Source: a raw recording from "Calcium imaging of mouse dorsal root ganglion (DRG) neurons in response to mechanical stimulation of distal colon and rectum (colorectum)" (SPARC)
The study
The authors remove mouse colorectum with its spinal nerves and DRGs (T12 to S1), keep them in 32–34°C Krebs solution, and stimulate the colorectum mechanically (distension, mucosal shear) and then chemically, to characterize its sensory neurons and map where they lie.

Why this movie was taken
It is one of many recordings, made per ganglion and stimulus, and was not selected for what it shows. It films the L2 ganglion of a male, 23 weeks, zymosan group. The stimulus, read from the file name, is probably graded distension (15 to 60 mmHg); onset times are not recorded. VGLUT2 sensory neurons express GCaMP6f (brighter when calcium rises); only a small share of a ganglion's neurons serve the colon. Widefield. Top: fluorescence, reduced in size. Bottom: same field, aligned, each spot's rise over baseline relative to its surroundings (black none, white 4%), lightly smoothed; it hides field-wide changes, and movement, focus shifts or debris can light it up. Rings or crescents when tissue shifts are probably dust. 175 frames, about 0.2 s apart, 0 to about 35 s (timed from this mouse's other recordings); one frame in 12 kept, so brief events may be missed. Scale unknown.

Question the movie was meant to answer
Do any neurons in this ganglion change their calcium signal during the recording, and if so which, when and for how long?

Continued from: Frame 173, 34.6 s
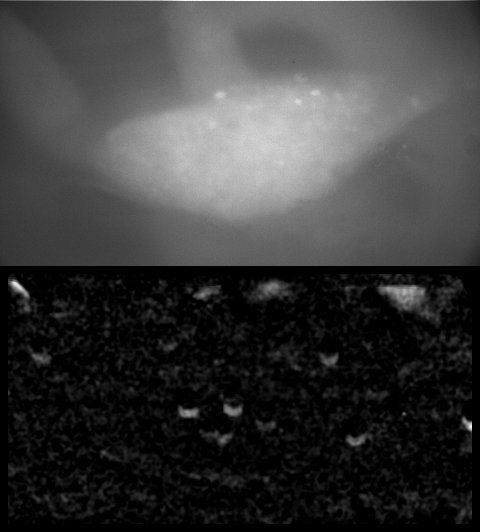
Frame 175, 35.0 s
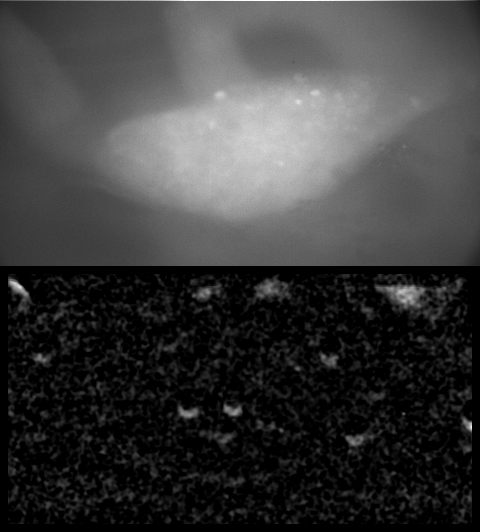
No neuron starts or clearly ends a calcium response in these last 0.4 s, and the ganglion stays at rest, with the dust crescents still on their lower sides. At 35.0 s the point at the lower deep cell weakens. Calcium may be starting to clear, but grain rises across the whole map, probably from less smoothing at the recording's end, so I would not read it as the end of firing.

My answer for this ganglion is therefore a few small sources with probable calcium rises. The deep upper cell (about 11.5 to 15 s) and the mid-ganglion cell (17.7 to 20 s, with weaker bursts near 1, 4, 16, 21 and 28 s) are the strongest. The source at 5.5 to 8.5 s, the upper-margin cell (2.4 to 6 s, then briefly twice more) and the lower deep cell (about 11 to 13.5 s and again from 31.4 s) come next, and the lower-margin one is weakest. Against four likely distension steps, none fires at every step or more strongly as pressure rises, so ongoing activity fits most of them better than distension responses.

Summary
The L2 ganglion houses sensory neurons. In colon afferents generally, wall stretch triggers spikes; these admit calcium to the soma, GCaMP6f brightens, and clearance dims it after firing stops. Here most neurons stayed quiet and a few small sources rose briefly. One at the upper margin was active from 2.4 to about 6 s, then weakly near 7.4 and 26 s. One inside the ganglion was active from 5.5 to 8.5 s. Of a deep pair, the upper lasted from 11.5 to about 15 s, with a brief return near 16.5 s; the lower rose from about 11 to 13.5 s and again from 31.4 s to the end. A separate mid-ganglion cell fired from 17.7 to 20 s, with weaker bursts near 1, 4, 16, 21 and 28 s. A weak candidate at the lower margin lasted from 22.5 to 24 s. The ganglion was displaced four times, about 5.6 to 10.4, 12.1 to 16.9, 18.5 to 23.4 and 24.9 to 29.9 s, each further than the last, and returned to its starting position each time. This is probably the graded distension pulling on the nerve. The shifts made fixed dust flare.

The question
Yes, a few neurons probably change their calcium signal, mostly for 1 to 3 s; the lower deep cell's last rise lasts at least 3 s. The best evidence is the deep upper and mid-ganglion cells, which rose 2 to 4% above their surroundings, kept their place through a shift and faded in still tissue. The same spots, with the upper-margin and lower deep ones, also light up in this ganglion's mucosal shear recording, where the tissue barely moves, so they are very probably cells. None responds to every displacement or more strongly to larger ones, and several start firing at rest. Earlier work classed colon muscle afferents by firing at all four steps or at 30 mmHg and above (PMC6513768), which none here matches. Distension sensitivity is therefore not shown, and colonic origin is doubtful: a mouse tracing study found colon neurons mainly in T8 to L1 and L6 to S1, not L2 (PMC11263295).

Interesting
1. The four displacements each last nearly 5 s, start every 6.5 s and grow roughly as 0.4, 0.65, 0.8 and 1. Another ganglion's distension recording has the same timing, while this ganglion's shear recording has one long shift. They probably mark 15, 30, 45 and 60 mmHg steps, with high confidence in the staircase and moderate in the pressures. Logging pressure with the camera would confirm it.

2. Most of the firing looks ongoing. Spontaneous calcium transients occur in lumbar ganglia during inflammation (PMC11017743), so zymosan could contribute, as could injury discharge from cut axons of other tissues; confidence in either cause is low. Recording without stimulation, blocking the nerve with lidocaine, and comparing saline mice would separate these.

3. The source at 5.5 s began with the first, smallest pull and ignored larger ones. It could be a rapidly adapting or desensitized stretch afferent, or chance; confidence is low. The mid-ganglion cell, the deep pair and their repeated bursts lie close together, perhaps by chance. Repeated distensions, colon tracing and optical sectioning would test both.

